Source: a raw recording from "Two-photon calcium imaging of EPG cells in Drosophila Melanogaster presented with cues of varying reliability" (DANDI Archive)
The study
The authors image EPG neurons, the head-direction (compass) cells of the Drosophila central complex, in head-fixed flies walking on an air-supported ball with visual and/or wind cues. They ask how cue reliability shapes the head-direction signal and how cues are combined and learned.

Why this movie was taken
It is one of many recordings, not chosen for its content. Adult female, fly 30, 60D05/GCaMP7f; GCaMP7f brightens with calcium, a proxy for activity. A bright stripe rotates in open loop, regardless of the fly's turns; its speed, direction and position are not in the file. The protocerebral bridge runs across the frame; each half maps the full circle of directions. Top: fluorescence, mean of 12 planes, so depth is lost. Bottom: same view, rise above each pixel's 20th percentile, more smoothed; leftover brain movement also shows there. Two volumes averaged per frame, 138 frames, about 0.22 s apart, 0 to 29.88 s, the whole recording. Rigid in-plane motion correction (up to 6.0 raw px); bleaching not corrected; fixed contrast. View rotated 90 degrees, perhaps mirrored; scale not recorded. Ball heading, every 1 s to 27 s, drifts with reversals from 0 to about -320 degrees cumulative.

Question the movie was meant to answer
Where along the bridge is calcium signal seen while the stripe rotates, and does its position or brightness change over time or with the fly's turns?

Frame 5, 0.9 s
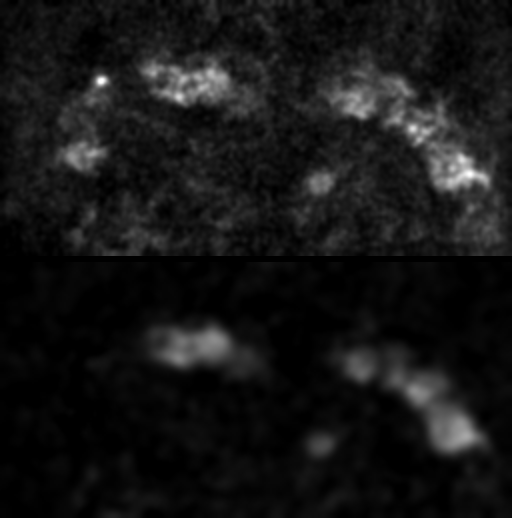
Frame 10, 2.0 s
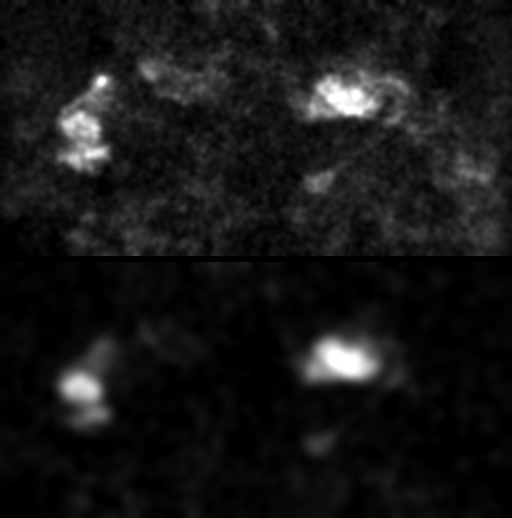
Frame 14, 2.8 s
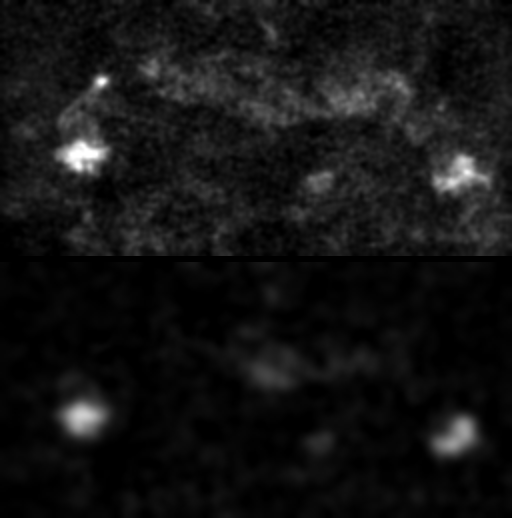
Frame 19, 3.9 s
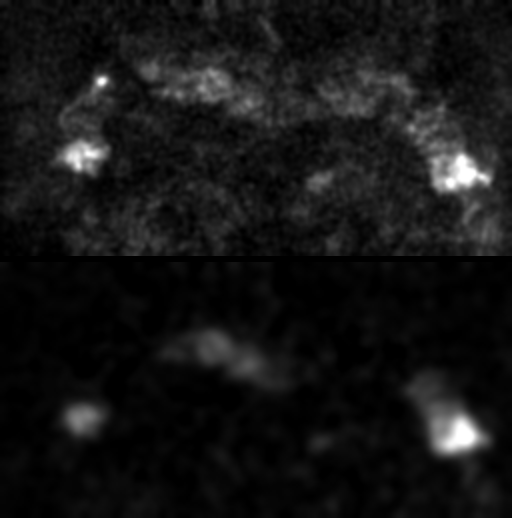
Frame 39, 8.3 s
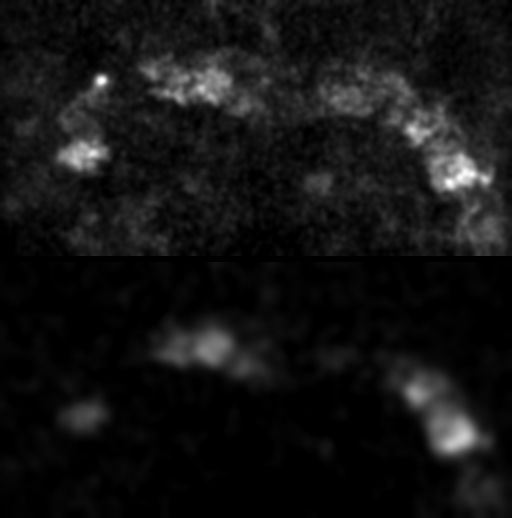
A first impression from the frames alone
An off-bump lateral site is lit on three successive turns before the jump, then largely absent. Seen: well after the bump has passed, this lateral glomerulus is lit at 3.9-4.1, 7.6-8.3 and 11.8 s, and in the first case it regains brightness after dimming. The jump follows the third occurrence and lands on the pairing that includes the same lateral region. At similar times after later seam crossings it is dark or nearly so (16.1, 23.8, 27.3 s). The three events are about 3.9 s apart, one turn each. Inference: a second candidate heading may have been weakly supported on each turn until it won at 12.2 s, after which the conflict was resolved, for example by plasticity of ring neuron to EPG synapses. Slow drift in imaged depth or slow calcium in this glomerulus could also produce it. The notes treated the early rekindling and the jump as separate events.

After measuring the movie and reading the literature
One compass site stays lit off-turn, then fades
In one recording of one fly, a spot at one end of its compass map stayed brighter than usual on three consecutive turns of a circling stripe, when it should have been dark, and then faded with no lasting shift of the compass.

First, what could not be done or came out against the finding. Individual depth planes, a calcium-independent signal and the stripe position are not available. The predicted jump was not found. The pattern did not clearly repeat (0 of 3 other open-loop movies; one of these unusable and one confounded).

The EPG bump follows the stripe at one turn per 3.88 s, so each glomerulus should light once per turn. The left outermost one (LO) stays raised on 3 of 3 named turns: off-bump 159, 127 and 134 raw units, against 105 on the partial turn before and 80-97 on the four after. Matched for bump position, the excess is 0.41, 0.22 and 0.44 of its range (null SD 0.11 per frame). It re-brightens on 2 of 3 turns. Other segments keep dark troughs. The second turn is the weakest, and the turns were chosen by eye after the fact.

Could the processing make this? The movie is the whole recording, so excerpting cannot. Averaging two volumes smooths about 0.2 s, too short. The mean of 12 planes could blend another structure or hide depth drift; against this, the extra light has the pixel pattern of normal LO activity (r = 0.98), and the neighbouring bright spot is stable. Clipping is excluded with unclipped pixels. Depth drift remains possible.

Is it a second heading? If so, the phase partner in the other half (D1) should rise too. It does weakly: 0.17, 0.09, 0.32 (null SD 0.12), at most 2 of 3 turns. Its match to LO is the best of any segment (r = 0.83), but LI and D2 also track LO across turns, and a model trained on later turns leaves D1 within its error. One EPG column reaching both halves would look the same. Locking to the fly's own heading is borderline and not significant (0.35, threshold 0.36), and negative in the same fly's other movie.

Did a candidate win at 12.2 s? No. LI crossings stay 3.81-3.93 s apart through it. Fast crossings also occur on turns when LO was dark (16.4, 24.4 s). LO remains raised after 12.2 s and fades by about 16 s. Plasticity is untested.

So: seen, a transient off-bump rise in one glomerulus in one fly; unknown, its cause. Nearest opened paper: PMC9729112, on jitter and remapping of EPG responses to an open-loop bar; the transient single-site episode is all that is left as new. The source paper fits one bump and discards poor fits; its rotating-stripe panel could not be viewed, and older key papers could not be opened.

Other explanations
(1) Weak secondary heading, bilateral and phase-matched, about 25%. For: D1 is the segment most correlated with the matched LO residual (r = 0.83; shift-null 95th percentile 0.26) and tracks LO across 8 turns (r = 0.93). Against: D1 clear on only 1-2 of 3 turns; with a model trained on later turns D1 excess is 0.06-0.08, about equal to its held-out SD of 0.07, and E2, F and G1 deviate as much; LI (0.97) and D2 (0.84) track LO across turns too. One column feeding both halves would give the same result. 
(2) Bump-position jitter or imperfect matching, about 15%. For: C, D2, LI, E1, G also correlate with the LO residual (0.42-0.65); D2, LI, E1, E2 have small excesses (0.05-0.10). Against: LO is 0.30-0.40 cycle from its preferred phase and the LO effect is far larger. 
(3) Depth drift, about 5-10%: planes were averaged, so not excluded. Against: peaks and nearby bright spot unchanged. Background steps (7.4-8.5, 16.1-16.8, 21.6-23.6 s) show some uncorrected movement or other background change, though not with LO's time course. 
(4) Self-motion-locked second bump, about 5%: borderline, not excluded. Heading-locking 0.35 against null 95th percentile 0.36 for one sign, 0.21 for the other; negative in the same fly's other movie.

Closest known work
Nearest opened: PMC9729112 (passages): EPG cells with a bar rotated in open loop; cycle-to-cycle jitter of preferred cue position, and abrupt remapping in a few cells after dopamine neuron activation. Same: open-loop rotating bar, cycle-to-cycle change in EPG responses. Differs: single-cell tuning, evoked, lasting; here one glomerulus is transiently lit off-bump with no remapping. What is left as new is only that three-turn episode. PMC12321575 (passages): same dataset, single-bump measures. PMC12724720 (passages): remapping of bump offset; no second site in passages read. PMC9584540 (abstract only): theory of several bumps. NOT opened: Seelig and Jayaraman 2015, Fisher et al. 2019, Kim et al. 2019; two ids I tried were outside the open collection. These are likely places for earlier reports, so absence in print is weakly established.

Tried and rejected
Bleaching: LI troughs fall only 61 to 49, unlike LO. Saturation: non-clipping pixels agree. Repeated frames: none. In-plane motion: bright spot shifts under 1 px. Turning velocity: r = -0.18 signed, -0.10 speed. Unwrapped PCA phase for the jump: unreliable, 7.72 turns against 6.68 with another method, so centroid intervals were used. Against my reading or weak: later-turn regression gives smaller LO excess (0.15, 0.15, 0.12; held-out SD 0.06); opposite-phase bump peak versus LO off r = -0.67 for A but only -0.15 for B and -0.37 for F (n = 8). Not run: plane-by-plane test, reference channel, stripe position, more recordings; the files given do not allow the first three.

